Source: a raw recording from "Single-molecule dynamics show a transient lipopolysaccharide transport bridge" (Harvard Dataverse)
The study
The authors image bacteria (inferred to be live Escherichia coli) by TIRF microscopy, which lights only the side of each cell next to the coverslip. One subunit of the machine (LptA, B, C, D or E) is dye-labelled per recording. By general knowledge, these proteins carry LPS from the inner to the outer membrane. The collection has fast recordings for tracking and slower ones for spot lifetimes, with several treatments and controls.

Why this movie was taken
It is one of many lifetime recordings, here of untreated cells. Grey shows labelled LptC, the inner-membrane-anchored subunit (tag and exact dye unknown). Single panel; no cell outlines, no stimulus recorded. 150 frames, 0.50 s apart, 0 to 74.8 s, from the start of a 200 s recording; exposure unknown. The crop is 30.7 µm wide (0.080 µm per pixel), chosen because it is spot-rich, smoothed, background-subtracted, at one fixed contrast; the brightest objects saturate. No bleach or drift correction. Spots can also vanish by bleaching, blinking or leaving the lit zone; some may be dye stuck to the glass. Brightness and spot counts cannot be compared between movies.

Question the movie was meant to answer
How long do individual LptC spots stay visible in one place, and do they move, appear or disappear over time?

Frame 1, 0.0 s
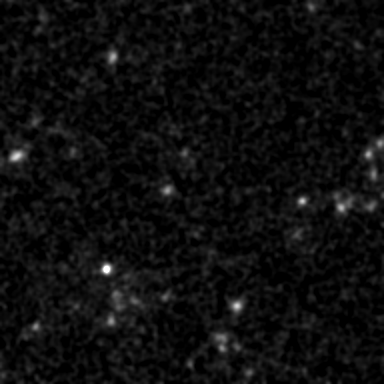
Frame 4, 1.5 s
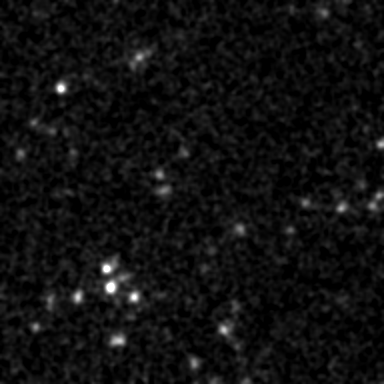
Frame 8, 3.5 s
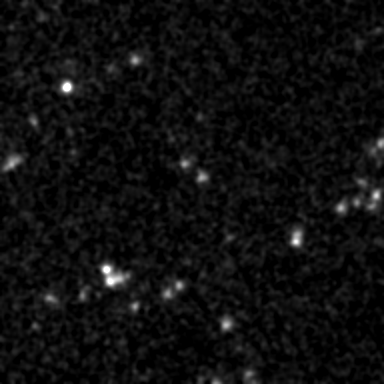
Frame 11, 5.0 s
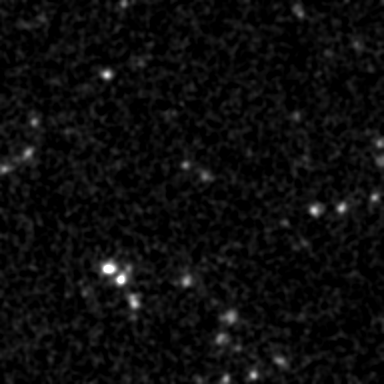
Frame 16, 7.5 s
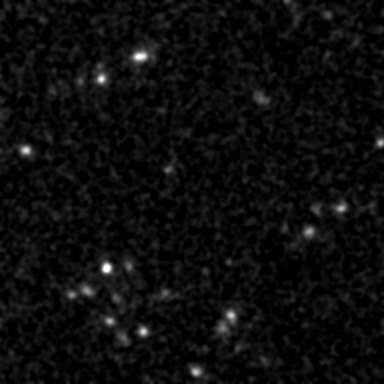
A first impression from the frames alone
Two adjacent LptC sites, about 0.8 to 1 µm apart, are reoccupied again and again over about 68 s. In the sampled frames, an LptC spot stands at almost the same upper position at 0.0, 14.6, 17.1, 34.1 and 40.2 s. Another stands at a lower position at 5.0, 9.0, 21.1, 25.6, 59.7 and 65.8 s (positions read by eye, about ±0.2 µm). Smears or dimmer signal come between. The notes treated this area as passing pairs or merging molecules and did not report the long-term reuse. One dye blinking for a minute is possible. The changes in brightness and the alternation between two positions could instead mean that different mobile LptC molecules are caught at two fixed places, such as LptD/E or LptB2FG sites that outlive each visit. If so, the site would be longer-lived than the bridge. Chance return inside one small lit cell face is the main rival.

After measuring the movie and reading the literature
Two "reused" LptC sites are passing molecules
Spots of the transport protein LptC do keep turning up in the same two parts of one small bacterium, but following every frame shows molecules moving along the cell and stopping briefly at different places, no more concentrated at two points than chance would give.

LptC is anchored in the inner membrane and helps form the bridge to the outer membrane. A place that catches one LptC after another would suggest a docking site that outlasts the bridge. Testing that fully needs fixed cells, LptD co-imaging and unsaturated raw data; none was available, so who returns, and to what, is untested.

The spots are real: all 11 re-measured frames show one near the upper or lower place, 0.86 µm apart. The first reading came from sparse stills. Excerpting is the likely source of the two-site impression: both places lie on one lit cell face about 3.5 µm long, and with every frame shown, streaks slide along it and through both places. Steps in this cell have a median of 182 nm per half second, against 43-89 nm for stationary spots. Linking finds 85 steps, against 28 in shuffled frames, so most but not all links are real.

The best pair of 200 nm windows holds 9 of 26 brief visits; a smooth distribution gives 9.6-10.3. That scan would catch two sites holding half the visits 92% of the time, but only 37% if they held a quarter. At the reader's own positions there is a slight lean, 13 of 26 against 10 expected, not significant (p 0.16). Four of eight upper visits lie within about 65 nm, which the narrow scan also finds expected. A test for two peaks proved too weak and is not used.

I then asked whether brief stops in LptC movies return to the same spot more often than mobile spots in the same footprint. They do, modestly: over five movies 1.85-fold at gaps of 4-12 frames, 1.33 and 1.28 at intermediate gaps, and 1.04 beyond 60 frames. Lasting sites would keep this flat, as simulated. But the steep fall comes from two movies; two others hold near 1.4-1.5 to 60 frames before falling, and one stays at 1.1-1.3. Flicker, broken tracks, slow patches or short-lived sites could each explain it. Spatial smoothing and 2x enlargement of the decoded movie limit localisation but do not create returns at gaps of seconds (inference).

The source paper could not be opened. The nearest paper I opened reports LptD islands and immobile outer-membrane proteins (PMC11912417), which makes fixed partners plausible but says nothing on LptC reuse.

Verdict, for this one cell: mobile molecules with brief stops in a small footprint, read as two sites from a few stills. Strong two-site reuse is unlikely; weak reuse is not excluded.

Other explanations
1. Two lasting docking sites (LptDE or LptB2FG) used by successive LptC molecules: about 7% for this cell. For: 25 and 20 hits; 13 of 26 visits within 200 nm of the listed places; LptD reported in islands and OMPs as immobile (PMC11912417). Against: p 0.16-0.22 at those places and 0.78-0.89 for the scan; motion through the sites. Weak reuse (25% of visits) would be missed 63% of the time.
2. One dye blinking for a minute at each place: about 2%. Against: visits scatter more than fixed spots; tracks arrive and leave. Fixed cells not available.
3. Broad zones favoured by cell shape, uneven TIRF contact or slow patches: about 10%, may add to the main explanation. For: most localisations fall in the upper half of the lit face. Not separable here; no cell outline.
4. Drift, repeated frames: below 1%. Fixed spots shift about 50 nm or less; consecutive frames all differ.

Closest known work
Nearest opened: PMC11912417 (passages): E. coli; LptD, labelled by antibody, lies in islands over the outer membrane; OMPs and LPS do not diffuse. Same: offers a possible fixed partner. Differs: no LptC, no single-molecule visits, no return test. Left as new: nothing established; only a modest, unexplained excess of LptC returns.
PMC10842706 (source; could not be opened): same data; whether it tests reuse is unknown.
PMC13742822 (opened, no match): abstract describes P. aeruginosa bridge-docking structures.
PMC3944529 (opened, no match): review of the Lpt machinery.
PMC8727689 (abstract only, not opened): degradation of Lpt components; not live-cell site reuse.

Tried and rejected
1. Silverman test of two peaks (p 0.28 and 0.445): dropped as evidence. Its own control, with half the visits at two sites, reached p<0.1 in only 13% (26 visits) and 40% (80 visits) of runs.
2. Axis-jitter null: its negative control also reached 1.2-1.4; not relied on.
3. Null drawn with replacement: duplicate draws made zero-distance pairs and ratios below 1; redone without replacement, where 0% fixed sites gives 0.87-1.13 in LptC movies.
4. LptA movie: 46 visits, 0-4 pairs per lag; no power.
5. Residual glued dye as source of the pooled excess: not supported as a full explanation; the pairs at 12-60 frame gaps lie in 17-46 separate 1.9 µm tiles per movie, though the top 3 tiles hold 15/38 (main) and 24/50 (other3).
6. Brightness of successive visits: saturation and overlap.
7. Threshold 35 localisation was too permissive (5364 spots); later counts use 70.

